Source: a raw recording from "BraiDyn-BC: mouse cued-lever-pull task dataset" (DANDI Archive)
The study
Wide-field calcium imaging of dorsal cortex was combined with behavioural measurements while 25 water-restricted, head-fixed mice learned over 15 sessions to pull a lever after a tone for water. The mice were also imaged at rest and, under anaesthesia, during sensory stimulation. The collection asks how cortex-wide activity relates to movement and to changes in behaviour during learning.

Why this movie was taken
It is an awake resting-state recording before the first training day: no tones or rewards, lever free to pull. Male VGluT1-Cre::Ai162 mouse VG1-GC#124, 101 days old; GCaMP6s in excitatory neurons, imaged through the intact skull (population signal, not single cells). Olfactory bulbs at top, visual cortex at bottom, left hemisphere on the left. Left panel: blue-excited fluorescence, fixed contrast. Right panel: blue minus violet dF/F against each pixel's 25th percentile in the clip, -5.1% (black) to +31.5% (white); some blood-flow signal may remain on vessels. 199 frames, 0-59.4 s, about 0.3 s apart, each averaging 9 raw frames, so faster events are blurred; an excerpt of a longer recording. Scale not recorded. Logged: licks 36.7 and 38.9-39.3 s, lever pull 39.3 s; load-sensor movement 0.3-0.4 until 32 s, 3.6-6.5 during 32-38 s, 1.5 during 38-40 s, then 0.4-0.8 (1 = session average).

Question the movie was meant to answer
How does activity across dorsal cortex vary over time and between regions and hemispheres in an untrained resting mouse, and does it relate to spontaneous movement?

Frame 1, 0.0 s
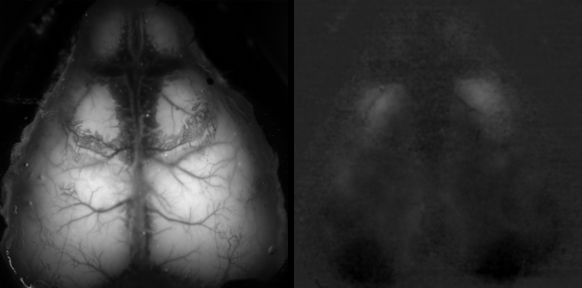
The whole dorsal cortex of an awake, head-fixed mouse is in view, from the olfactory bulbs through frontal motor, somatosensory and retrosplenial areas to visual cortex, with the sagittal sinus separating the hemispheres and pial vessels branching over both. Excitatory neurons carry GCaMP6s, so dF/F reports calcium entry summed over many spiking cell bodies and active dendrites and axons, smoothed by the sensor's slow decay. Thalamic input and long-range cortical connections drive these areas, callosal axons couple matching regions of the two hemispheres, and in other studies arousal and movement raise activity widely. With no tone or reward, the recording asks how much of this activity arises spontaneously and whether it follows the animal's own movements.

The cortex starts in a quiet state with one local exception: frontal motor areas of both hemispheres are moderately active, the right patch slightly stronger and broader, while parietal and midline cortex sit near their low baseline. Posterior visual cortex is below its reference on both sides, probably a trough in local activity, though incompletely removed blood-flow signal could contribute. Load-sensor movement is low, so the frontal activity accompanies no large body movement; small whisker or facial movements, which were not logged, remain possible.

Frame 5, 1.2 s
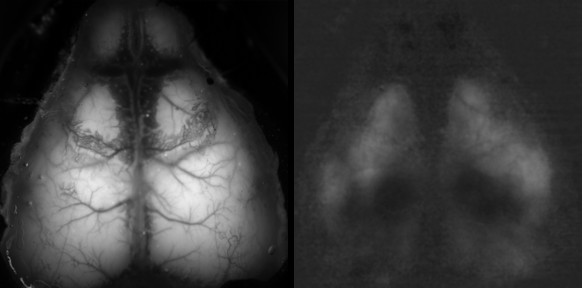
Activity spreads out of frontal motor cortex into somatosensory cortex on both sides, forming an oblique motor-to-lateral-sensory band. Most of this recruitment happens within 0.3-0.6 s; afterwards the frontal signal stops growing while the lateral end, probably whisker and face representations, strengthens and extends backward, more strongly on the right. Near-simultaneous recruitment of matching areas fits shared thalamic or arousal drive plus callosal coupling; the order suggests motor-to-sensory cortical projections also contribute, though frame averaging and slow GCaMP6s kinetics prevent proof of a travelling wave.

Parietal cortex behind the band does not join: its low-signal zone shifts medially and is clear on both sides by 1.2 s, perhaps through reduced excitatory drive or local inhibition. The visual trough fills within about a second, so it was transient, though blood-flow signal is not excluded. Load-sensor movement stays low, but transient vessel-edge lines suggest slight brain motion, so a small whisker, face or postural movement could accompany this.

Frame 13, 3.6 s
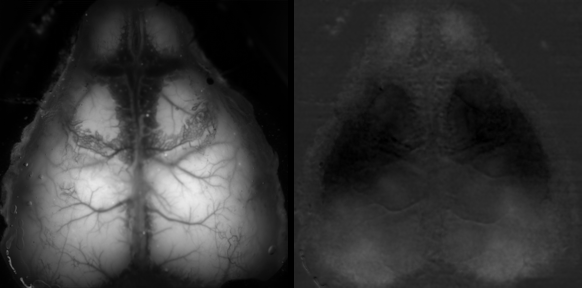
The frontal-somatosensory network fires a second bout and then falls silent, while visual cortex becomes active in its place. The first bout has largely faded by 1.5 s, except in right somatosensory cortex. Frontal motor and adjoining anterior somatosensory cortex are active again on both sides at 2.1-2.4 s, more broadly on the right, without the posterior lateral end recruited earlier. At 3.0 s frontal motor cortex fires once more almost alone, so it can be driven without its sensory partner. By 3.3 s the lateral sensory part has dropped below baseline while frontal motor cortex is fading; by 3.6 s both are deeply low, and posterior visual cortex is moderately active in both hemispheres.

Such rapid bilateral alternation resembles the slow synchronous fluctuations of quiet wakefulness. The silence probably reflects withdrawn thalamic and recurrent excitation, perhaps with adaptation and local inhibition. Blood inflow adds little: blue fluorescence of the band falls about 7% from 3.0 to 3.6 s, while the violet reference, inferred from the two panels, falls by less than 1%. Both olfactory bulbs begin to brighten at 3.6 s in blue fluorescence as well, which blood inflow would darken, so bulb activity, perhaps sniffing, is possible; vessel outlines show that slight brain motion accompanies it. Load-sensor movement remains low, so large body movement is an unlikely driver, but a brief arousal or facial movement could pass unlogged.

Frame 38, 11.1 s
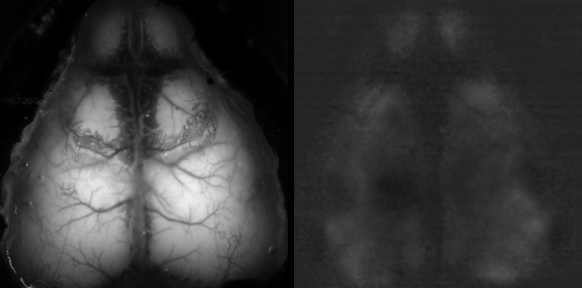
The frontal-somatosensory network stays silent for about six seconds and then returns in bouts from 9.3 s. Its trough is interrupted by a frontal brightening at 3.9-4.2 s, when the whole image, skull margin included, brightens because the inferred violet reference drops by some 2-3% everywhere; that easing, and part of the olfactory-bulb peak of about 8%, is therefore probably not extra spiking. The trough is deepest at 5.1-5.7 s, nearly fills at 6.6 s, and then shallower troughs recur at 7.5, 8.1 and 8.7-9.0 s. At 6.6-7.2 s a small right somatosensory patch is active without a left match. Frontal and lateral areas rise on both sides at 9.3-9.6 s, leaving an oblique low sensory strip by 9.9 s, and fire a broader bout at 10.2-10.8 s that reaches posterior lateral cortex and is waning by 11.1 s.

Visual cortex runs on its own schedule: it falls below baseline at 6.0-6.3 s while frontal areas are still low, then is active from about 7.5 s and stays so as the frontal bouts resume. Front and back are therefore not a strict seesaw, as the last note's "alternation" implied; partly separate thalamocortical loops probably drive them. A right parietal focus at 8.4-9.9 s, much weaker on the left, shows that callosal coupling does not enforce symmetry.

Vessel outlines return with the 8.7 s trough, so slight motion or blood flow may contribute. Load-sensor movement stays low.

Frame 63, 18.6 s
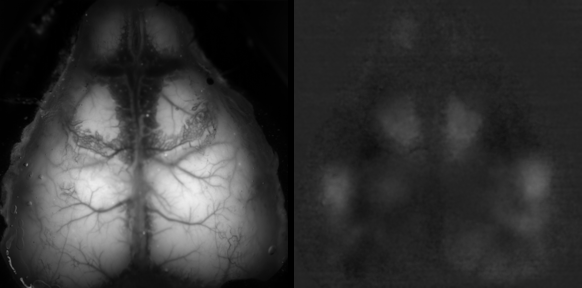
Cortex switches from one motor-sensory network to another. The frontal-somatosensory band fires strongly on both sides at 11.4-12.0 s and in repeated bouts to 14.1 s; lateral cortex just behind it is deeply low on the right at 12.3 s, then fills. Visual cortex, active at 12.3 s and longest on the right, has largely faded by 13.5 s, and the olfactory bulbs dip on both sides at 13.5-15 s. As the band weakens, medial posterior cortex, probably retrosplenial and medial visual, rises at 14.4-15.0 s.

At 15.6-15.9 s medial motor cortex and a posterior lateral patch become active together on both sides while visual cortex is deeply low. Frontal, midline and lateral areas then co-activate around a low parietal core at 16.2 s, before anterolateral cortex falls to its floor at 17.1 s. The medial motor and posterior lateral pair returns at 17.4 s, peaks at 18.3 s (patches about 10-13% above baseline) and persists at 18.6 s, the right patch stronger throughout. This pairing suggests whisker motor and barrel cortex, which are reciprocally connected in mice; auditory cortex is a less likely identity for the patch. The earlier band is therefore more likely mouth, face or forelimb cortex than whisker cortex, as I had suggested.

Competing thalamocortical drive and local inhibition may produce the switch; in mice trained to lick after a whisker touch, whisker-evoked activity is likewise followed by a brief reduction in orofacial sensorimotor cortex (PMC8285666). Load-sensor movement stays low, but unlogged whisking could contribute.

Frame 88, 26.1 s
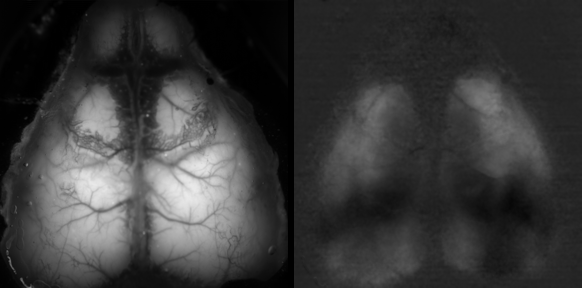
The putative whisker network yields to the anterolateral motor-sensory network only after several seconds of switching. At 19.5-19.8 s the posterior lateral patches fade and frontal motor cortex becomes active, but it is deeply low again by 20.4 s. By 21.0-21.3 s medial motor, anterolateral and posterior lateral areas are co-active on both sides, while visual cortex is deeply low. Such co-activation weakens my earlier suggestion that the two networks compete, yet by 21.6-21.9 s anterolateral cortex has collapsed while medial motor and posterior lateral cortex remain active.

Anterolateral cortex recovers from 22.2 s, is strong at 22.5-23.7 s, deeply silent at 24.3-25.2 s and active again from 25.8 s. Visual cortex joins both later bouts, so front-back coupling changes within seconds. At 26.1 s only the medial part of right visual cortex participates, whereas the left is more broadly active. The cortex between front and back stays low in both bouts, perhaps through local inhibition.

At 24.6-24.9 s nearly the whole cortex is quiet, which suggests a shared loss of thalamic or neuromodulatory drive. Blood inflow explains little of it, since blue fluorescence falls with no drop in the inferred violet reference. Load-sensor movement stays low, so large body movement is an unlikely driver; small orofacial movements remain possible.

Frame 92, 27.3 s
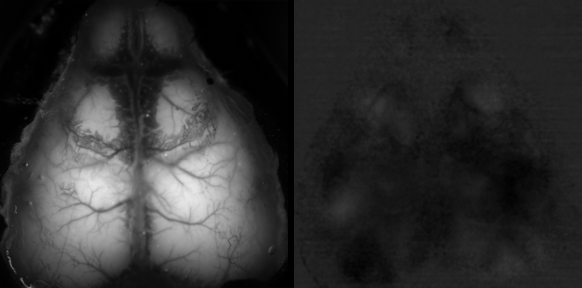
The anterolateral bout ends in another near-global quiet state, reached region by region rather than by a single switch-off. Visual cortex leads: its activity fades by 26.7 s and its left side is deeply low by 27.0 s, when medial frontal cortex has also dropped. Anterolateral cortex outlasts both, then collapses between 27.0 and 27.3 s, leaving weak frontal motor remnants on both sides. This order suggests separate loss of thalamic drive to visual and sensorimotor circuits. The final fall looks fast for GCaMP6s decay, but blue fluorescence drops about 4% with no change in the inferred violet reference, so blood inflow is not the explanation; an abrupt, synchronous stop in firing is likelier.

The parietal trough eases at 26.4-26.7 s while anterolateral cortex is still active, so any inhibition there is not locked to the whole bout as I had implied. Symmetry weakens at the end: a faint left posterior lateral patch, perhaps barrel cortex, appears as matching right cortex is deeply low. Low load-sensor movement again argues against a large body movement.

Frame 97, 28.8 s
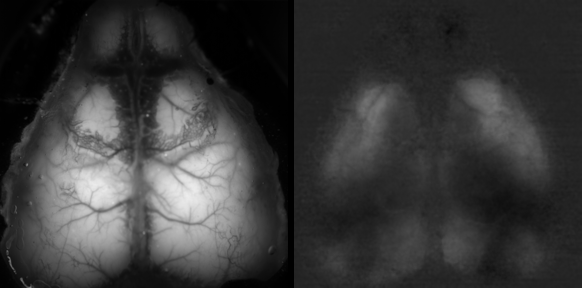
The anterolateral motor-sensory network refires almost at once, and posterior cortex joins about a second later. By 27.6 s activity regrows on both sides from the weak frontal motor remnants, so the quiet state was only a brief pause. The left band first reaches back to the posterior lateral patch, probably barrel cortex, which is fainter on the right. That extension is gone by 27.9-28.2 s, while the frontal-to-lateral band strengthens until 28.5 s, slightly broader on the right.

Posterior cortex meanwhile sinks deeply on both sides, then visual and medial posterior areas, perhaps including retrosplenial cortex, become active between 28.5 and 28.8 s. Such an abrupt rise suggests synchronous spiking under fresh thalamic or corticocortical drive more than slow blood clearance. The delay supports partly separate front and back drive. A low parietal-lateral strip persists between them, clearest on the right.

Vessel edges at 28.2-28.5 s suggest slight brain motion or blood-flow residue. Load-sensor movement remains low, but small orofacial movements are possible.

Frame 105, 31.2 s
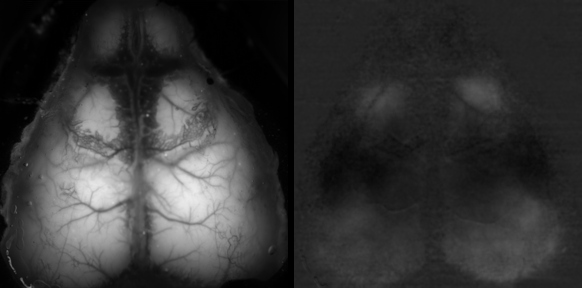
Sensorimotor cortex sustains its bout for almost 2 s, then hands over to posterior cortex, and frontal motor cortex restarts without its sensory partner. The frontal-to-lateral band dips at 29.1-29.4 s, peaks near 29.7 s and is still active on both sides at 30.6 s, while medial posterior activity waxes and wanes, mostly weaker on the left. Between 30.6 and 30.9 s the band collapses, left lateral cortex going lowest, as visual and posterior lateral areas become more active, more strongly on the right. The inferred violet reference barely changes, so the collapse is mainly a loss of calcium signal.

By 31.2 s frontal motor patches are active again, the right stronger, while lateral somatosensory cortex is low on both sides. Motor cortex is thus again driven apart from the band, as at 3.0 s, probably by its own thalamic or frontal recurrent input.

Vessel edges at 30.9-31.2 s suggest slight brain motion or blood-flow residue. Logged movement rises only after 32 s, so frontal activity could be preparatory, but similar bouts occurred earlier without such movement.

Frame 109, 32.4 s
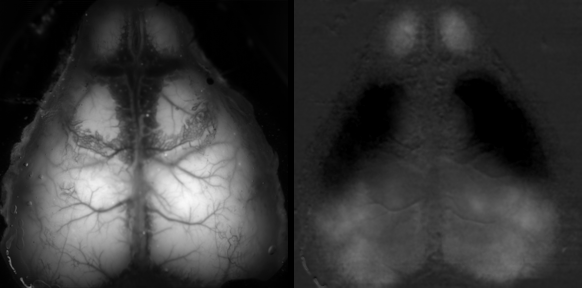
Around the start of the stronger movement, anterolateral sensorimotor cortex is silenced while posterior cortex and the olfactory bulbs become active. The load sensor is known only as 2 s averages, low for 30-32 s and high for 32-34 s, so movement may have begun at any time after 32 s. The frontal motor bout fades by 31.5 s and is gone by 31.8 s, so it is less likely to be the preparatory activity I suggested. Lateral cortex is already low, and between 31.8 and 32.1 s the whole frontal-to-lateral network falls to its floor on both sides, while medial frontal cortex is nearly spared. Blue fluorescence falls with little change in the inferred violet reference, so withdrawn thalamic drive and local inhibition explain this better than blood inflow.

Visual and posterior lateral areas strengthen from 31.5 s and the parietal trough fills; a small right parietal focus emerges by 32.1-32.4 s. The putative barrel patches stay near baseline, so the active lateral region lies behind them and is probably lateral visual, auditory or association cortex. Arousal could recruit these areas ahead of body movement.

Both bulbs brighten from 31.8 s to about 8%; rapid sniffing changes mitral and tufted cell firing even without odour (PMC6306510). The same trio, bulb and posterior rise with anterolateral silence, appeared at 3.6-4.8 s with the load sensor quiet, so it can arise without large body movement.

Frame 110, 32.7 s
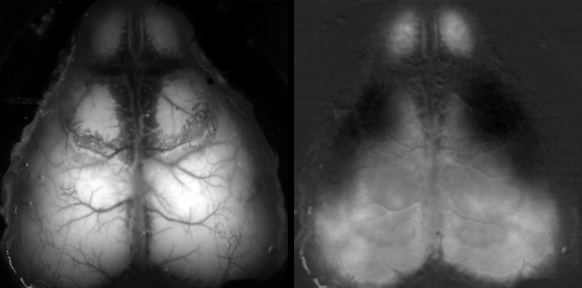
Posterior cortex moves into a broad, bilateral active state within 0.3 s of the last frame, during the stronger load-sensor movement. Visual, parietal, retrosplenial and posterior lateral areas all jump together, from roughly 4-9% to 13-18% above baseline. The right parietal focus is now one peak within this wider activity, with a weaker left counterpart, and the low parietal core of earlier bouts is gone. Medial frontal cortex joins, more strongly on the left, and the olfactory bulbs brighten further. The putative barrel patches rise only a few percent, so the lateral part of this state is mostly not barrel cortex.

This breadth, unlike the earlier regional bouts, suggests a shared arousal signal combined with movement-related thalamic drive; in other mouse studies, cholinergic and noradrenergic axons across dorsal cortex rise sharply with facial movement and walking (PMC10238096). Anterolateral cortex leaves its floor in the same step: its lateral somatosensory part is back near baseline, while the frontal motor core stays 2-3% below, so recruitment remains selective. The midline sinus brightens almost as much as the cortex beside it, so scattered light adds to the apparent spread.

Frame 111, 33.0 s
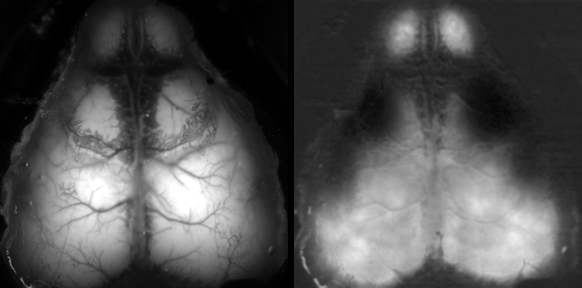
Posterior cortex keeps recruiting as the stronger movement continues, now with little change in which areas take part. Visual, retrosplenial, parietal and posterior lateral areas all rise further on both sides, so excitatory neurons are probably still firing at a raised rate while GCaMP6s sums their calcium entry; right visual cortex is now strongest, near 26%. The parietal foci grow out of this shared rise, nearly equal on the two sides, and a smaller right focus appears ahead of them. These may be trunk or limb somatosensory or posterior parietal cortex, driven by body feedback on top of arousal. Uneven peaks within a common rise fit a global signal plus region-specific thalamic input.

Medial frontal cortex and the olfactory bulbs also strengthen, the bulbs perhaps with faster sniffing. Within the anterolateral network only the frontal motor core remains below baseline, by 2-3%; its lateral somatosensory part has returned to baseline, perhaps helped by light scattered from behind. Movement has therefore not yet recruited this network into a bout. The midline also brightens, so scattered light probably still widens the apparent spread.

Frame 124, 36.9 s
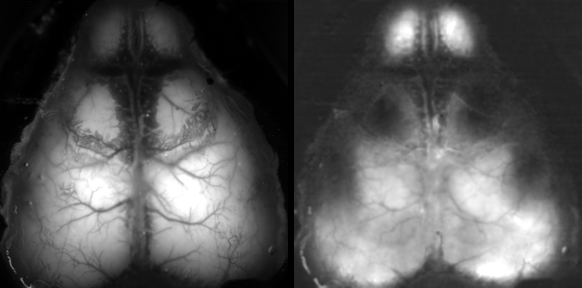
Posterior cortex holds its active state for about four seconds while the stronger movement continues, and limb-related areas now stand out within it. By 33.6-34.2 s the parietal foci become distinct bilateral patches, the right stronger and with a smaller patch ahead of it, and they persist to 36.9 s. These are probably hindlimb, trunk and forelimb somatosensory cortex, driven by touch and proprioceptive input through the thalamus; this is now likelier than posterior parietal cortex. Posterior lateral and visual cortex fluctuates around them, right visual cortex peaking at 33.6 s and again by 36.0-36.3 s, so drive to each region varies within a shared arousal state.

Anterolateral cortex climbs back to its resting baseline, the lateral part first and the frontal core by about 35 s, at least as far on the left, without firing a bout. It lifts by only another 1-2% at 36.6-36.9 s, when the 36.7 s lick and a midline flash of brain motion coincide, so this cannot be assigned to licking. The olfactory bulbs reach a first peak near 35.7 s, perhaps reflecting sniffing.

Darkening vessels suggest dilation, and blood flow shapes these signals: in visual cortex blue fluorescence already eases after 33.6 s while the inferred violet reference falls about 5%, so part of the sustained plateau comes from the correction.

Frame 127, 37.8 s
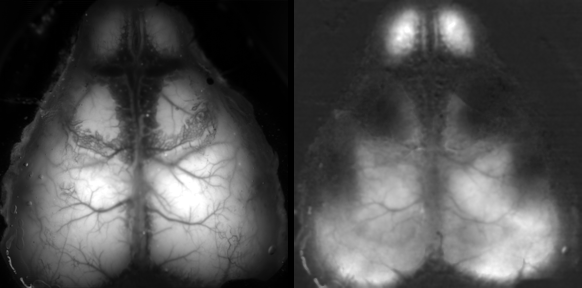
Posterior and limb-related cortex stays active but begins to ease as the stronger movement nears its end. From 37.2 s the paired parietal patches, probably hindlimb, trunk and forelimb cortex, dim slightly and gradually on both sides while keeping their outlines, the right still stronger. Visual cortex weakens a little too, whereas right posterior lateral cortex remains strongly active. A modest fall in thalamic and arousal drive would explain this, with GCaMP6s decay and lingering blood-flow signal smoothing it. The midline brightening vanishes within one frame, so it was probably brain motion.

Anterolateral sensorimotor cortex stops recovering and sinks back by a percent or two. More than a second after the 36.7 s lick it has shown no bout beyond the small lift at 36.6-36.9 s, which ended along with the brain motion; GCaMP6s has now had time to report one, so that single lick did not clearly recruit this network. The olfactory bulbs remain strongly active, dipping at 37.5 s and recovering.

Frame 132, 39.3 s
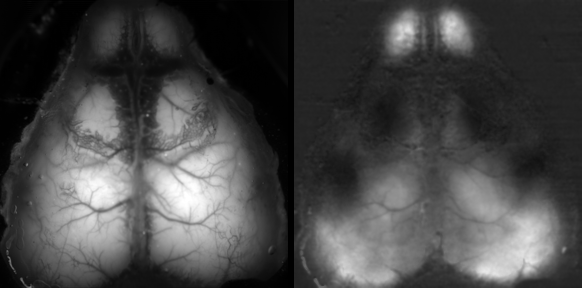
Limb-related cortex winds down as the stronger movement subsides, while posterior lateral and visual cortex lags behind it. From 38.1 s the paired parietal patches keep dimming on both sides, and the smaller right patch ahead of them, probably forelimb cortex, has nearly merged into its surroundings by 39.3 s. Medial frontal cortex fades too. This gradual loss fits less touch and proprioceptive input through the thalamus, smoothed by GCaMP6s decay. Posterior lateral and lateral visual areas instead hold and strengthen briefly at 38.7 s, then start to fall at 39.0 s, losing about a fifth of the right-hand signal by 39.3 s, so whisker, auditory or visual drive within a waning arousal state may have outlasted limb input by about a second.

Anterolateral cortex fires no bout. It lifts by 1-2% at 38.7 s, about when licking starts at 38.9 s, but sinks back to baseline by 39.3 s while licking continues, leaving two separate low zones; this is too weak and brief to call a licking response. No forelimb or motor rise precedes the 39.3 s lever pull, and GCaMP6s has had little time to report any response to it. The olfactory bulbs brighten again to a second peak at 38.4-38.7 s, as high as the first, then dim, perhaps as sniffing slows.

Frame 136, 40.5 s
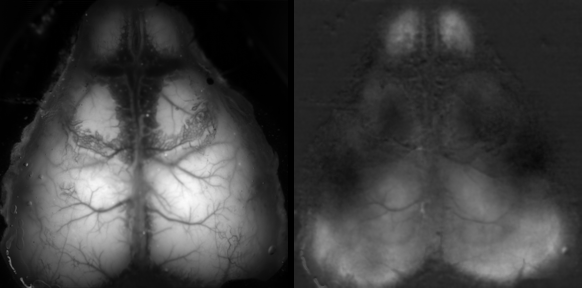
Posterior cortex now loses its drive as the movement ends, while anterior sensorimotor cortex stirs briefly. Posterior lateral and lateral visual areas, already falling since 39.0 s, pause at 39.6 s and then fade on both sides through 40.5 s to roughly half of their 39.3 s level, leaving a brighter outer rim. The parietal limb patches and olfactory bulbs keep dimming. This broad decline around the load-sensor drop at 40 s fits waning arousal and fewer sensory signals, drawn out by GCaMP6s decay and blood-flow recovery; the timing weakens the idea of a separate, lasting visual or auditory drive.

Frontal motor and adjoining sensory cortex brightens on both sides at 39.6-39.9 s, by 2-4% across the band and about 5% at the frontal motor sites. By 40.5 s this has mostly faded and the lateral troughs have deepened again, especially on the right. The rise follows the 38.9-39.3 s licks and the 39.3 s lever pull within half a second. In the same mouse during later training, lick-and-pull bouts recruit this same band within 0.3 s, by about 6%, so an orofacial or forelimb response is plausible, but one small bilateral event cannot be separated from a spontaneous fluctuation.

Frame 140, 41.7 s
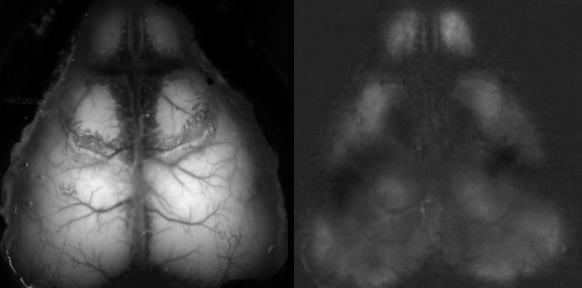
The anterolateral motor-sensory network fires its first clear bout since before the movement, as posterior cortex settles toward rest. Lateral sensorimotor cortex first sinks again at 40.8 s, most on the right, though less deeply than at 32 s. Frontal motor areas then brighten on both sides from 41.1 s, the left slightly ahead, and by 41.7 s the activity reaches lateral somatosensory cortex, confining the trough to a narrow strip behind the band. This frontal-to-lateral recruitment repeats the resting pattern. It starts almost 2 s after the lever pull, with no lick logged, so a spontaneous bout is more likely than a direct motor response. Bouts were absent for about 10 s, longer than the 6 s pause at 3.3-9.3 s that came without logged movement; the movement-aroused state may have suppressed them, and waning arousal may now permit them, though part of such a pause can arise at rest.

Visual and posterior lateral areas fade steadily, consistent with falling drive and slow GCaMP6s and blood-flow recovery. The probable limb patches dim less than their surroundings, perhaps through residual somatosensory drive. The olfactory bulbs stop fading at about 8-12%, the right brightening slightly from 41.1 s.

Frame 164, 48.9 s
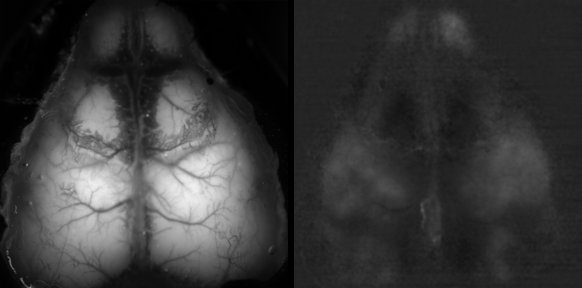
Cortex returns to its resting pattern of shifting regional bouts, with traces of the movement state fading more slowly. The anterolateral band extends further laterally on both sides by 42.9 s, is strongest at 43.5-44.1 s and has nearly collapsed by 45.3 s, while visual cortex sinks. It fires a second bout at 45.6-46.2 s. Limb and posterior lateral areas then rise again, especially on the right, by 46.5 s as the frontal part fades. By 47.7 s frontal and lateral cortex are quiet, with right posterior visual cortex active and little match on the left.

By 48.9 s lateral somatosensory cortex, probably including barrel cortex, is active bilaterally while medial motor cortex is low, so the putative whisker pair need not fire together.

The right limb patch's rebound at 46.2-46.5 s, and the left patch's persistence, exceed simple GCaMP6s decay; the rebound is present in blue fluorescence itself, so renewed thalamic drive is likelier than residual blood-flow signal. The bulbs hold near 8-10% until about 47.7 s and then dim, the left first, perhaps as sniffing-related drive wanes. Load-sensor movement stays low, so these bouts again need no large body movement.

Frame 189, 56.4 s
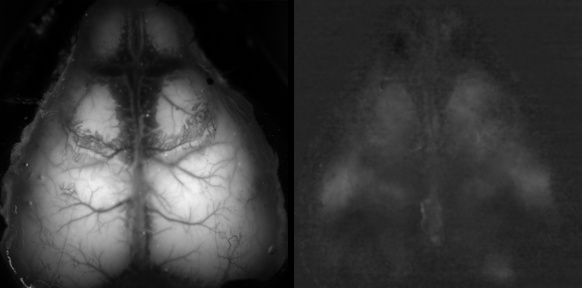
The anterolateral motor-sensory network gradually regains the lead, fires three bouts, then gives way to the putative whisker network. Lateral sensory cortex stays active at 50.1 s. By 51.3 s activity extends forward on both sides, and the frontal-to-lateral band fires at 51.9-52.5 s, again at 53.7 s and most strongly at 54.6-55.2 s, weakening in between. Cortex just behind the lateral end is low bilaterally at 55.2 s, yet by 56.4 s a posterior lateral patch there, probably barrel cortex, is active with medial motor cortex while the band has weakened. This swap resembles the 17.4 s pairing and partly revives the competition idea I had weakened, but only as an occasional tendency: over the resting periods the two networks are, if anything, weakly correlated. Shifting thalamic drive and local inhibition could produce either relation.

Visual cortex is low mainly on the right at 50.1 s, then medially on both sides at 52.8 s. The left limb patch outlasts its right counterpart, so its drive is partly lateralised. The bulbs' movement-related signal has nearly gone, the left dipping below baseline at 51.3 s. Load-sensor movement stays low, though whisking is possible.

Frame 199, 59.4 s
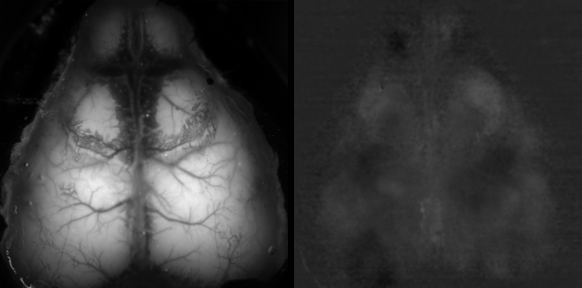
The putative whisker network fires twice, then hands over to the anterolateral network, which collapses as the recording ends. At 56.7 s the posterior lateral patches and medial motor cortex peak together with the anterolateral band, so the two networks need not exclude each other. The patches fade by 57.3 s and return on both sides at 57.6-57.9 s with broad frontal motor activity. By 58.5 s the left patch is gone and a frontal-to-lateral band has formed, longer on the right; by 58.8 s both sides carry a crescent along the lateral margin, with low cortex behind it. This rapid handover fits shifting thalamic drive to neighbouring sensorimotor circuits, with local inhibition possible. At 59.4 s weak frontal remnants persist beside shallow bilateral parietal-lateral troughs; the inferred violet reference hardly changes, so blood inflow adds little to the fall.

Right visual cortex is low from 57.6 to 58.8 s, then recovers as the left sinks, so visual drive is partly lateralised. The bulbs brighten by only 2-3% at 57.0-58.2 s, perhaps with sniffing, so their activity does not require body movement. Load-sensor movement stays low: regional bouts recur at rest, whereas the one larger movement accompanied sustained posterior activation, an association resting on a single episode in this recording.

